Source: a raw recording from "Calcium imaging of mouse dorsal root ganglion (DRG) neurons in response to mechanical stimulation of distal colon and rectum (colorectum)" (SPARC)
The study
The authors remove mouse colorectum with its spinal nerves and attached T12 to S1 DRGs, keep them in warm Krebs solution, and image whole ganglia while stimulating the colorectum mechanically (distension, mucosal shear) or chemically, to characterise colorectal sensory neurons and map their positions.

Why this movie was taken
It is one of many recordings across ganglia, animals and stimuli, not chosen for its content. It shows the T12 DRG of a female mouse, 16.7 weeks, saline group. The stimulus, inferred from the file name, is probably graded distension (15 to 60 mmHg); onset times are not recorded. VGLUT2 sensory neurons express GCaMP6f (brighter when calcium rises); only a small share of a ganglion's neurons serve the colon. Top: widefield fluorescence, reduced in size. Bottom: same field, aligned, each spot's rise over baseline relative to its surroundings (black none, white 6%), lightly smoothed; it hides field-wide changes, and movement, focus shifts or debris can light it up. 175 frames, 0 to 34.8 s, one kept in 12, so brief events can be missed. Scale not recorded.

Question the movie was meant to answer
Do any neurons in this ganglion change their calcium signal during the recording, and if so where and when?

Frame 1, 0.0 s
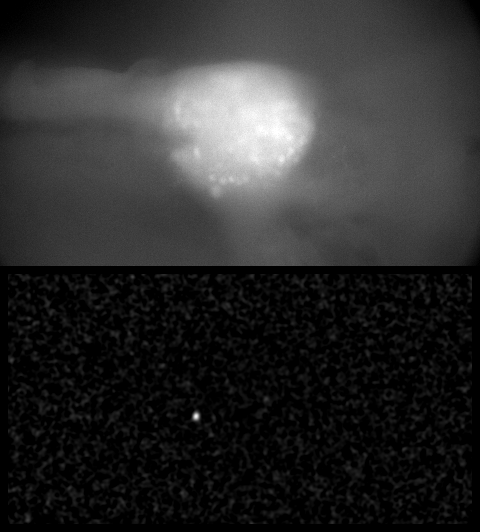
The T12 ganglion holds the cell bodies of sensory neurons, packed into the bright mass between a nerve trunk or root on one side and a fainter one leaving below. Each neuron is pseudounipolar: its single axon splits, one branch running to peripheral tissue and the other to the spinal cord. When the colorectum is stretched, mechanically gated channels in the endings depolarise them, and spikes travel past the ganglion and can invade the soma. There they open voltage-gated calcium channels, and GCaMP6f brightens as it binds the incoming calcium, then dims over hundreds of milliseconds or longer as calcium is cleared. Distension, probably the stimulus here, would test which few T12 neurons serve the colon.

At the start, nearly the whole ganglion is quiet, but one neuron already has raised calcium. It stands near the top of the 6% scale and coincides with a distinct bright soma at the ganglion margin, beside the notch near the trunk. The spot's compact size and match to a soma favour a neuron over debris. It probably fired just before or as recording began, either spontaneously or under a stimulus already present. The brightness of the other somata reflects resting calcium, GCaMP expression and overlapping out-of-focus cells, so it does not itself indicate firing.

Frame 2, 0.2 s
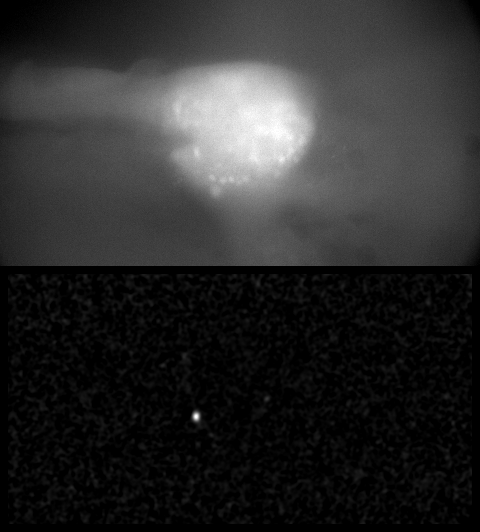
The same neuron beside the notch still holds raised calcium, with no sign of recovery: its signal stays at or near the top of the 6% scale and is, if anything, slightly fuller than before. A brief burst that had ended before recording would probably have begun to dim by now, though DRG somata can clear calcium slowly and 0.2 s is short. Continued calcium entry from ongoing spikes is therefore plausible, but a slow decay or a lasting calcium elevation would look the same, and a signal near the display limit could hide a small change.

The signal stays fixed on the same bright soma, which weakens drifting debris as an explanation. The rest of the ganglion shows no clear response. One faint point deeper in the cell mass appears in both frames, but it is too weak to call activity. With no recruitment of other neurons, nothing here marks the onset of a stimulus.

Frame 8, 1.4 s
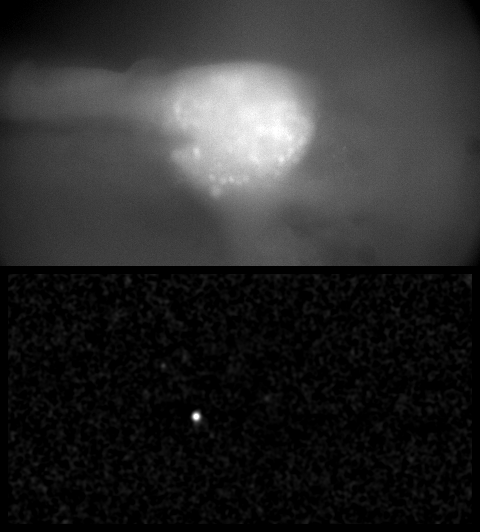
The neuron beside the notch has kept its calcium high for over a second, and the level has crept up: its signal now saturates the 6% scale over a wider, rounder area, and the soma itself brightens gradually in the raw view rather than in one jump. A soma recovering from a single brief burst should be dimming by now, so this weakens the slow-decay reading. Repeated spikes, each opening voltage-gated calcium channels before the previous load is cleared, would hold such a plateau. Tonic firing from a sustained stretch or spontaneous discharge could both do this, and the frames cannot separate them.

A focus change or a shift of this soma is an unlikely cause, because other somata in the ganglion keep their position and contrast over the same interval. Two faint patches near the trunk-side margin hover just above background, too weak to count as responses. No other neuron has clearly joined, so there is still no sign of a stimulus recruiting a group of afferents.

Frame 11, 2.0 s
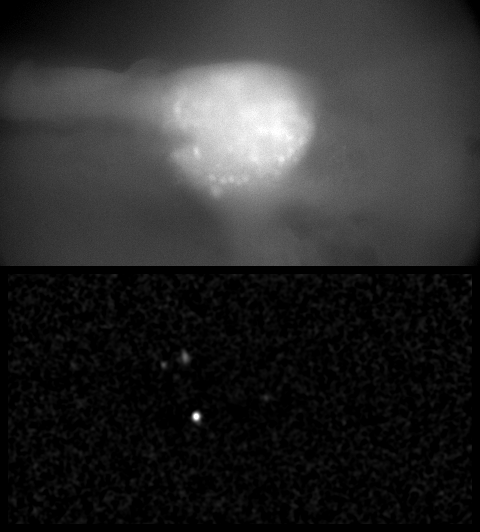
A second site in the ganglion has begun to gain calcium. Near the margin where the trunk enters, a patch barely above background at 1.4 s strengthens step by step to 2.0 s, reaching about 40% of the 6% scale. One spike or a short burst usually lifts GCaMP6f within about a tenth of a second, so a ramp this slow would fit calcium building up over repeated spikes. The patch is blurred and elongated, so it could be a neuron below focus or two overlapping cells. Tissue movement is an unlikely cause, since the ganglion's position and the contrast of its other somata hold steady.

A smaller spot closer to the trunk also begins to climb, from about 15% to over a quarter of the scale, so two neighbouring cells may be starting together. The faint point deeper in the cell mass stays too weak to call. The notch neuron still saturates the display, consistent with continued calcium entry. Two weak, gradual rises do not establish a stimulus onset.

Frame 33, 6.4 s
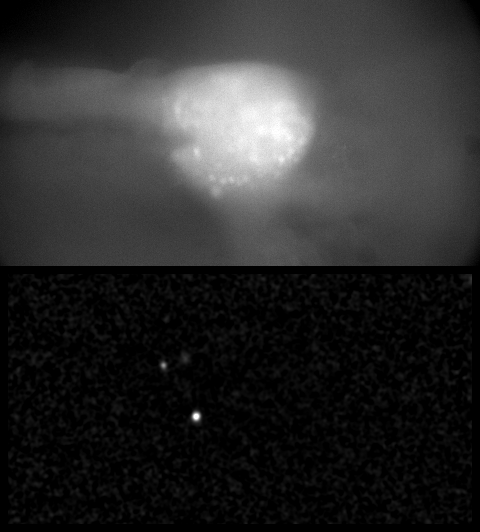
Several neurons are now gaining and losing calcium on separate schedules. The elongated site at the trunk-side margin holds raised calcium from about 2.2 to 5.0 s, dips at 5.4 s, partly recovers at 6.0 s and falls to a fifth of the 6% scale by 6.4 s. A plateau of about three seconds, then a stuttering decline, would fit a neuron whose firing thins out while pumps, exchangers and mitochondria clear its calcium. The smaller spot closer to the trunk climbs to about half of the scale by 5 s and holds there, compact like a single small soma.

A further small soma in the middle of the ganglion also switches on. In the raw view it brightens from about 2.8 to 5.6 s, by roughly 3% against its surroundings, and then stays bright. The relative display hardly shows it, probably because a cell that stays bright for most of the recording sets its own baseline. A ramp of nearly three seconds fits repeated spikes loading the soma.

The other somata keep their contrast, so these courses are not focus drift. The ganglion shifts very slightly at about 5.8 s, perhaps a first distension step, but most rises began earlier. The notch neuron stays saturated.

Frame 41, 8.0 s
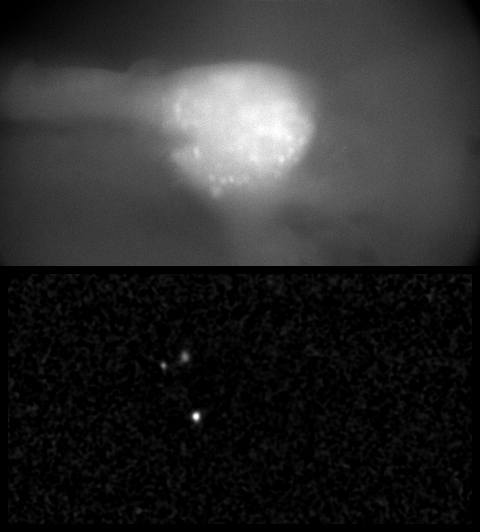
The elongated site at the trunk-side margin gains calcium a second time. It finishes its fall, reaching a low of under a tenth of the 6% scale at about 7.0 s, then reappears faintly at 7.4 s and climbs to just over 40% by 8.0 s. A near-complete return to baseline followed by a new rise would fit a neuron that fires in bouts: a pause lets pumps and exchangers clear the calcium, and renewed spikes reopen voltage-gated channels. The rise, over about half a second, suggests several spikes rather than one.

The smaller spot closer to the trunk has stopped climbing and wavers around 45 to 50%, so its calcium entry and clearance are roughly balanced. One site swings widely while its close neighbour stays level, and other somata keep their contrast, which makes tilt or focus movement an unlikely explanation.

The notch neuron stays saturated, and the small soma in the middle of the ganglion stays bright in the raw view. No other cells join, so the second rise does not by itself mark a stimulus onset.

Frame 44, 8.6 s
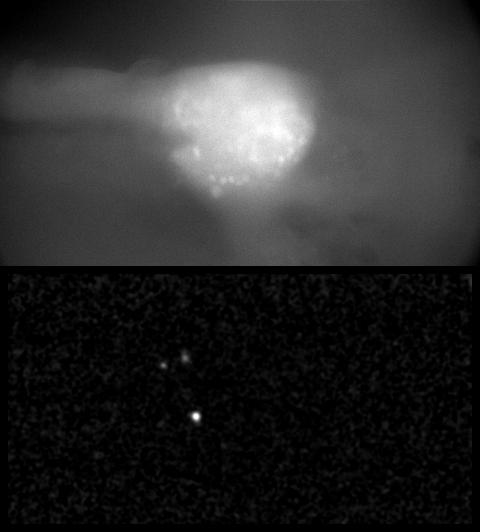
The elongated site at the trunk-side margin has stopped gaining calcium and begun to lose it. Its second rise peaks at about 8.2 s, near half of the 6% scale, then drops to under 40% by 8.6 s, a step larger than the flicker between frames. If this is a neuron, spiking has probably slowed or paused, so that pumps and exchangers now remove calcium faster than voltage-gated channels admit it.

The smaller spot closer to the trunk dims only slightly over the same interval, to about 40%. Other somata keep their contrast, so a focus shift does not explain either change.

The notch neuron stays saturated with no sign of recovery, consistent with continued calcium entry. No further cells join, so there is still no sign of a stimulus recruiting a group of afferents.

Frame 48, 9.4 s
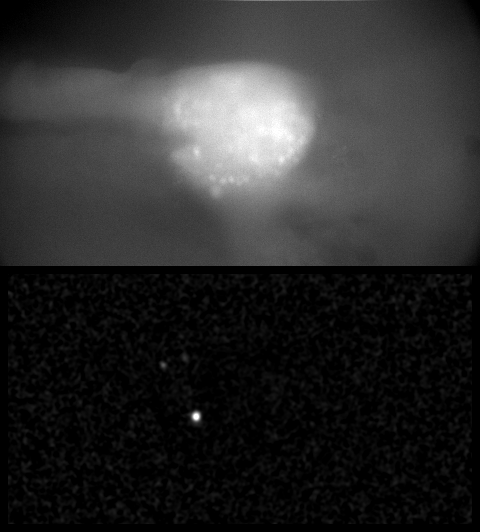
The elongated site at the trunk-side margin is now clearly losing calcium. Its signal falls step by step to just under 20% of the 6% scale by 9.4 s. If this is a neuron, its second bout of firing has probably ended or thinned out, and calcium removal now outpaces entry. The first rise held for about three seconds, but this one fell soon after its peak, which would fit a shorter bout with fewer spikes. Halving within about a second is close to how fast GCaMP6f recovers in these somata, 1 to 2 s to baseline (PMC6513768), so firing may have stopped outright.

The smaller spot closer to the trunk dims more slowly, by about a quarter to 30% of the scale, and is now the stronger of the two. A shared focus shift is unlikely, because other somata keep their contrast and the notch neuron is, if anything, slightly brighter in the raw view. No other neuron joins, and nothing marks a stimulus starting or ending.

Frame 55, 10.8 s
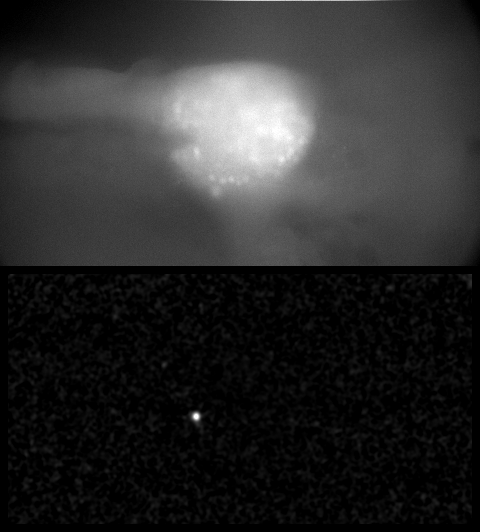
The two weaker sites near the trunk are both losing their calcium signal. The elongated site at the margin reaches background by about 9.8 s, completing its second rise and fall. If it is a neuron, pumps and exchangers have cleared the load from that bout. The smaller spot closer to the trunk declines smoothly, from about 30% of the 6% scale at 9.4 s to 20% at 10.0 s and a little over 15% by 10.8 s. It has been fading since about 8 s, slower than GCaMP6f alone would impose, so its firing has probably thinned rather than stopped at once.

The notch neuron still saturates the display, but its saturated core narrows by 10.8 s and the soma is roughly a tenth below its level at 9.4 s in the raw view, a first sign that calcium entry is easing. A faint shoulder on its trunkward side grows over the same seconds. It moves against the main soma, so it is probably a separate small cell or the neuron's own axon stem. Other somata keep their contrast, which argues against a focus shift. The sites began falling at different times, which argues against an abrupt stimulus offset.

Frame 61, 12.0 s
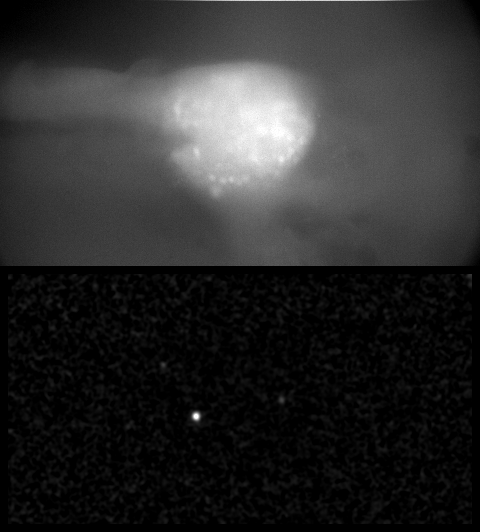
A third weak site begins to gain calcium, this time in the far half of the ganglion, deep in the cell mass away from the trunk. It lifts out of background from about 11.0 s and is compact and stronger by 11.8 to 12.0 s, about a quarter of the 6% scale. The same spot brightens in the raw view while its neighbours do not, so this is probably a few spikes in one neuron rather than a shift of brightly textured tissue.

The smaller spot closer to the trunk sinks almost into background around 11.2 to 11.4 s, then partly recovers by 11.8 s. If it is a neuron, it has probably resumed sparse firing. The two sites rise within a second of each other on opposite sides of the ganglion. The ganglion also shifts very slightly at about 12.0 s, which could be a distension step, but both rises started before it, so they cannot be called responses to it.

The notch neuron still saturates the display, though in the raw view it is slightly dimmer again, which supports a slow easing of calcium entry.

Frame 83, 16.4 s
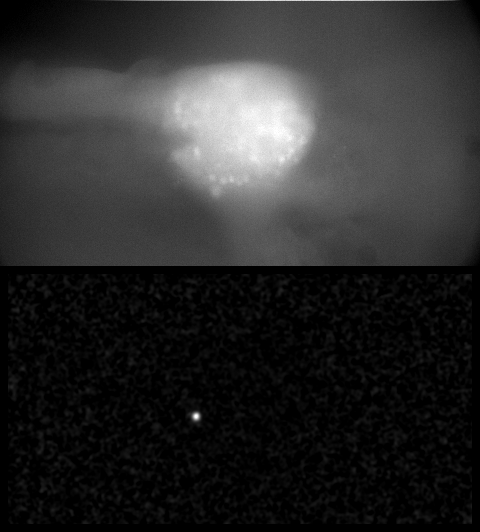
The ganglion is returning to a state in which, on the relative display, only the notch neuron clearly holds raised calcium. The site deep in the far half stays up for about four seconds, strongest around 13.0 s at 30% of the 6% scale, then fades from about 14 s and is lost in background by 16.2 s. That persistence, matched in the raw view, supports a real, weak signal, and its slow fall would fit a neuron that fired sparsely and then cleared its calcium. The smaller spot nearer the trunk fades earlier, by about 13.4 s, so the two sites' shared rise at 12.0 s now looks more like coincidence than a common drive. The elongated site reappears for under a second around 15.6 s, long enough for one or a few spikes but not a third bout.

The notch neuron stays near the top of the scale, but its saturated core has nearly gone by 16.4 s, and in the raw view its rise is about a quarter below its peak near 5 s. Firing that slowly adapts would do this. Other somata keep their contrast, so a focus shift explains neither this nor the weak sites' fading. The small soma in the middle of the ganglion stays bright in the raw view.

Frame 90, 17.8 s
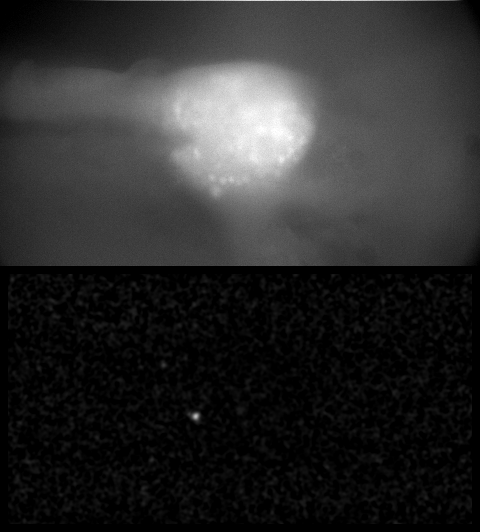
The notch neuron is losing calcium at last. Its signal leaves saturation at about 16.8 s and slides to about two thirds of the 6% scale by 17.8 s, far faster than the slow easing before. Fewer spikes would let pumps, exchangers and mitochondria remove calcium faster than voltage-gated channels admit it. The fall steepens towards the end of the interval, so firing has probably thinned sharply or stopped. No abrupt stimulus offset can be identified.

The smaller spot nearer the trunk returns from 16.8 s and holds at about a fifth of the scale, which would fit renewed sparse firing. The elongated site lifts briefly at 17.2 to 17.8 s, about the length of a transient from one or a few spikes.

The notch signal is lopsided because the shoulder on its trunkward side keeps its own brightness while the main soma dims. That independence suggests a neighbouring small cell or the neuron's axon stem rather than tissue movement. Other somata hold their contrast and position, so the dimming is calcium loss rather than defocus.

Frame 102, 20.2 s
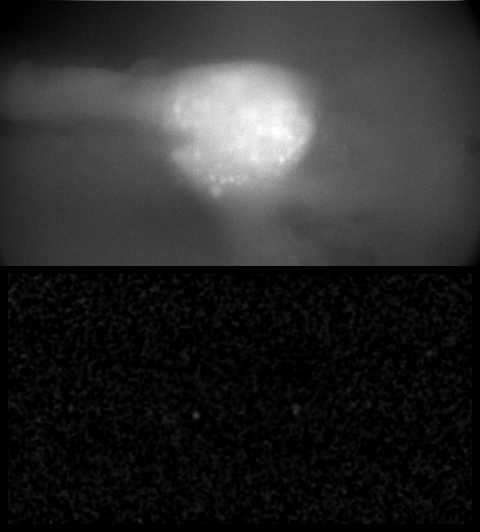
The notch neuron loses most of its raised calcium in two stages. Its signal halves between about 17.4 and 18.4 s, rises slightly to 45% of the 6% scale around 19.0 to 19.2 s, then falls again to about a fifth by 20.2 s. Halving in about a second is close to the 1 to 2 s that GCaMP6f takes to return to baseline in these somata (PMC6513768), so spiking probably stopped or became very sparse. The small rebound, also seen in the raw soma, would fit one or a few late spikes before pumps, exchangers and mitochondria resume clearing the load.

The ganglion shifts slightly at about 18.8 to 19.0 s, perhaps as the colorectum is stretched further and pulls on its nerves. The rebound begins at about the same moment, but one coincidence cannot show a response. Other somata keep their contrast, so the large fall is calcium loss, not defocus.

The smaller spot near the trunk drops into background by 19.2 s. A soma near the far margin brightens abruptly at 20.0 to 20.2 s, the shape expected of a single spike or a short burst, and the elongated site flickers near 19.6 s.

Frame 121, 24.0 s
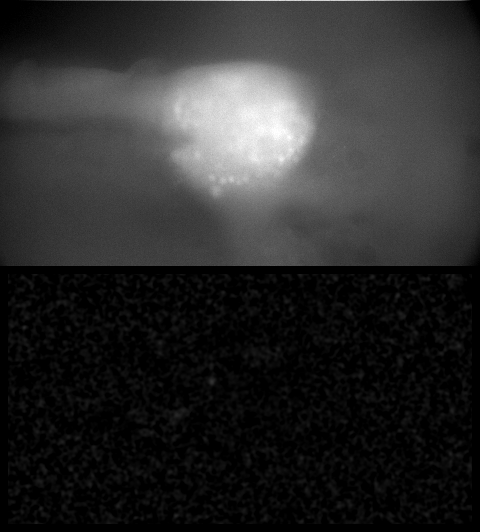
The notch neuron finishes recovering. Its last raised calcium drops to a trace by 20.8 s, is lost in background by about 21.5 s, and does not return by 24.0 s. After at least 16 s of high calcium, spiking has probably stopped or become too sparse to detect, letting pumps, exchangers and mitochondria restore a lower level. The dimming steepened near 16.8 s, so the main fall took between four and five seconds. The soma is still visible in the raw view at a steady, much lower brightness. The brief transient at the far margin is gone by about 21 s.

A diffuse patch appears just trunkward of this cell as its glow goes, and persists weakly. It spreads along the ganglion edge rather than forming a soma, so it is better explained by the lost glow of its bright neighbour or slight tissue displacement than by firing.

A compact spot inside the trunk-side half appears at 23.2 to 23.6 s and holds at about a fifth of the 6% scale, probably a neuron beginning to fire. The ganglion shifts slightly at about the same time, perhaps as one distension step ends, but a single coincidence cannot link them. Nothing shows coordinated recruitment.

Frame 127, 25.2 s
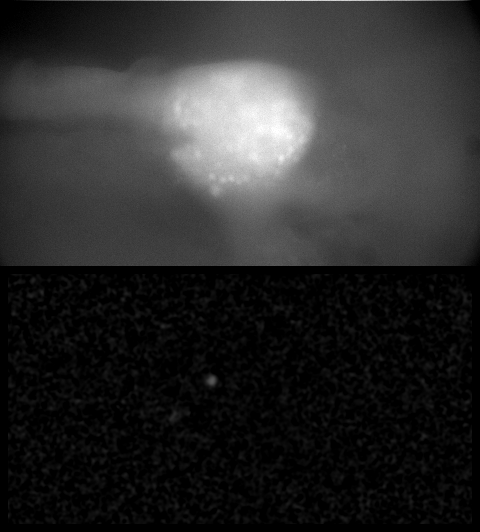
A neuron inside the trunk-side half of the ganglion is firing more strongly. The compact spot strengthens from just under a fifth of the 6% scale at 24.0 s to nearly 40% by 24.6 s, then holds near a third to 25.2 s. A rise over roughly half a second followed by a plateau fits several spikes loading the soma with calcium until pumps and exchangers balance the entry. The soma brightens in the raw view too, while other somata keep their contrast, so a focus change does not explain it.

At 25.2 s the whole ganglion jumps sideways within one frame interval, by a small fraction of a soma's width. The same kind of jump occurs at nearly the same time in another distension recording of this ganglion but not in its mucosal-shear recordings. It is therefore probably the start of the highest pressure step, as the stretched colorectum pulls on its nerves. This neuron's rise began about two seconds earlier, so that step did not start it.

The weak patch beside the notch persists without forming a clear soma, so nothing shows the notch neuron firing again.

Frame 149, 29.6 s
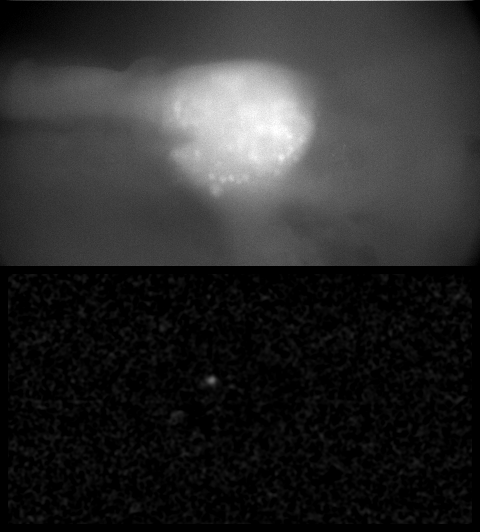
The neuron inside the trunk-side half is still holding raised calcium, and its rise continues after a pause. Its signal climbs from about a third of the 6% scale to half by 26.8 s, peaks at about 60% around 28.0 s, then eases to about 40% by 29.6 s. Staying high for over four seconds after a stepwise rise would fit repeated spiking, with voltage-gated channels admitting calcium about as fast as pumps and exchangers remove it.

The ganglion stays displaced throughout, creeping slightly further, as expected if the colorectum is being held stretched. The second climb falls within this hold, so stretch could have added to the firing. But the rise began before it and the signal eases while the hold continues, so the link is weak. Other somata keep nearly the same contrast, so a focus shift is an unlikely cause of the dip.

The shoulder site beside the notch neuron brightens again from about 25.4 to 28.6 s while the notch neuron stays silent, which supports a separate small cell there, though displacement at this edge is not excluded. The adjoining patch becomes almost ring-like, fitting displaced tissue. Nothing shows a group of afferents joining during the displacement.

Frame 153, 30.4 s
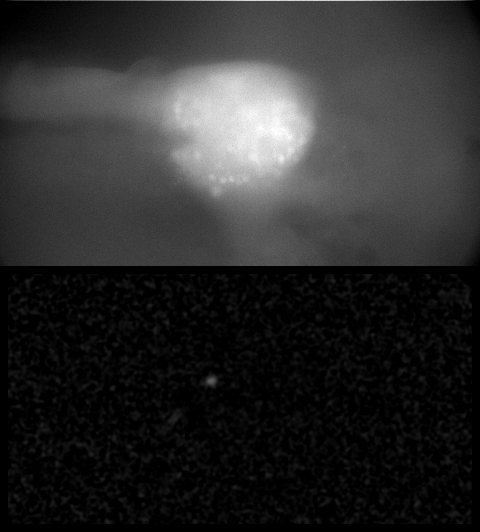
The ganglion snaps back towards its earlier position at 30.0 s, about five seconds after it was displaced. Published recordings from this type of preparation used 5 s pressure steps (PMC6513768), so this is probably the release of the highest distension. If so, the stretched colorectum stops pulling on its nerves here, and mechanically gated channels in its endings should close.

The neuron inside the trunk-side half shows no abrupt change at that moment. Its signal is just over 40% of the 6% scale at 29.8 to 30.0 s and about 35% at 30.4 s, continuing the slow decline that began at 28.0 s. Had stretch alone been driving its spikes, GCaMP6f should now begin a clear fall, but 0.4 s is too short to judge. Occasional spikes or slow clearance of a large load would both fit.

The patch beside the notch changes from a ring into a faint streak along the ganglion edge as the tissue moves back. A soma would not reshape this way, which supports tissue displacement over renewed firing. No other neuron joins.

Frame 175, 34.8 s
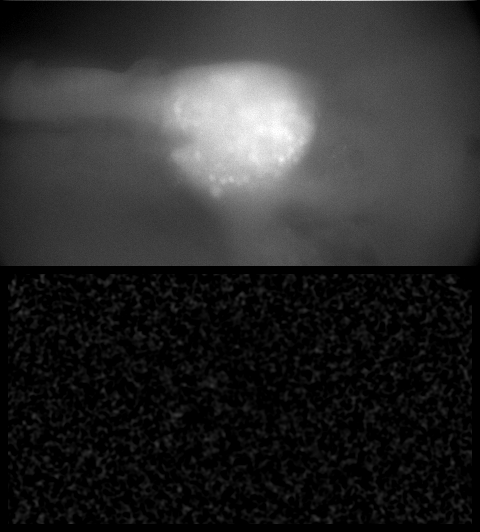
The neuron inside the trunk-side half loses its raised calcium, though not smoothly. Its signal falls to under 30% of the 6% scale by 31.0 s, rises again to nearly 40% at 31.6 s, then drops to under a quarter by 32.6 s and to a trace from 34.0 s. The rebound would fit a few more spikes more than a second after the probable release of distension, so its firing outlasted the stretch. Spiking then probably became very sparse, letting pumps, exchangers and mitochondria clear the soma. Other somata keep their contrast, so this is not defocus. The heavier grain at 34.8 s would hide a weak residue.

The small soma in the middle of the ganglion has stayed bright in the raw view since about 5.6 s and dims only slightly from about 33 s. The patch beside the notch keeps changing shape along the ganglion edge, so it gives no evidence of renewed firing.

Over the recording, three neurons show convincing, sustained calcium elevations, and several weaker sites show smaller ones. None starts with the clearest movement, at 25.2 s, so spontaneous discharge or another drive is at least as likely as distension. The movie cannot identify any of them as a colorectal afferent.

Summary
Sensory neurons in the T12 ganglion send one axon branch to peripheral tissue and another to the spinal cord. Spikes passing the ganglion can invade the soma and open voltage-gated calcium channels, and GCaMP6f reports the calcium that enters. Here most neurons stayed quiet, and activity was sparse and staggered. The neuron beside the notch already had raised calcium at 0.0 s, peaked near 5 s, eased by about a quarter to 16.4 s, and lost the rest by about 21.5 s with a small rebound near 19 s. A small soma in the middle of the ganglion gained calcium from about 2.8 to 5.6 s and stayed bright to the end; the relative display hardly shows it. A neuron inside the trunk-side half gained calcium from 23.2 s, peaked near 28.0 s and was almost at background by 34.0 s. Weaker sites probably are neurons too: an elongated trunk-side site rose twice (about 1.4 to 7.0 s and 7.2 to 9.8 s), a smaller spot nearby rose to about 5 s, faded by 13.4 s and returned from 16.8 to 19.0 s, and a deep far-half site was up from about 11.0 to 16.2 s. A far-margin soma showed one brief transient at 20.2 s.

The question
Largely answered for which cells change and when. Three neurons very probably changed their calcium. The notch neuron is high at 0.0, 6.4 and 12.0 s but much dimmer at 24.0 s. The central soma is absent at 2.0 s and bright from 6.4 s in the raw view. The neuron inside the trunk-side half emerges at 23.4 s, is strongest around 28.0 s and is gone by 34.8 s. The weaker sites are also visible in the raw view while other somata keep their contrast, so focus drift does not explain them. Stimulus times are not recorded, but the ganglion jumps at 25.2 s and returns at 30.0 s, with fainter shifts near 5.8, 12.0, 19 and 23.5 s. A very similar jump and return occurs in another distension recording of this ganglion, not in its two mucosal-shear recordings, so it is probably the highest pressure step. No neuron clearly starts with it. The notch neuron was active before any visible shift and is also active in shear recordings, so its firing is not specific to distension. Its onset precedes this recording, and brief events may have been missed.

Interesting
1. The notch neuron eases slowly for about ten seconds, then halves in about one second, near the 1 to 2 s recovery of GCaMP6f in DRG somata (PMC6513768). This could mean slowly adapting firing that then stops. I am confident of the time course, less so of the cause. Recording its spikes during imaging, with timed pressure steps, would test it.

2. The elongated site rises twice, with a dip and partial recovery at the end of the first rise, and flickers again near 15.6, 17.4 and 19.6 s. It could be a neuron firing in bouts, perhaps driven by colorectal contractions, which is a guess. Confidence that its calcium changes is fair; confidence in the rhythm is low. Recording luminal pressure, with and without a smooth-muscle relaxant, would test it.

3. The central soma switches on and stays on here, yet in a mucosal-shear recording of the same field it switches on at about 5 s and fades over some 15 s. It could be spontaneously active, or sensitive to more than one stimulus. That it is a real cell seems fairly sure; its drive is unknown. Repeated stimuli interleaved with unstimulated periods, plus retrograde labelling from the colorectum, would distinguish these.

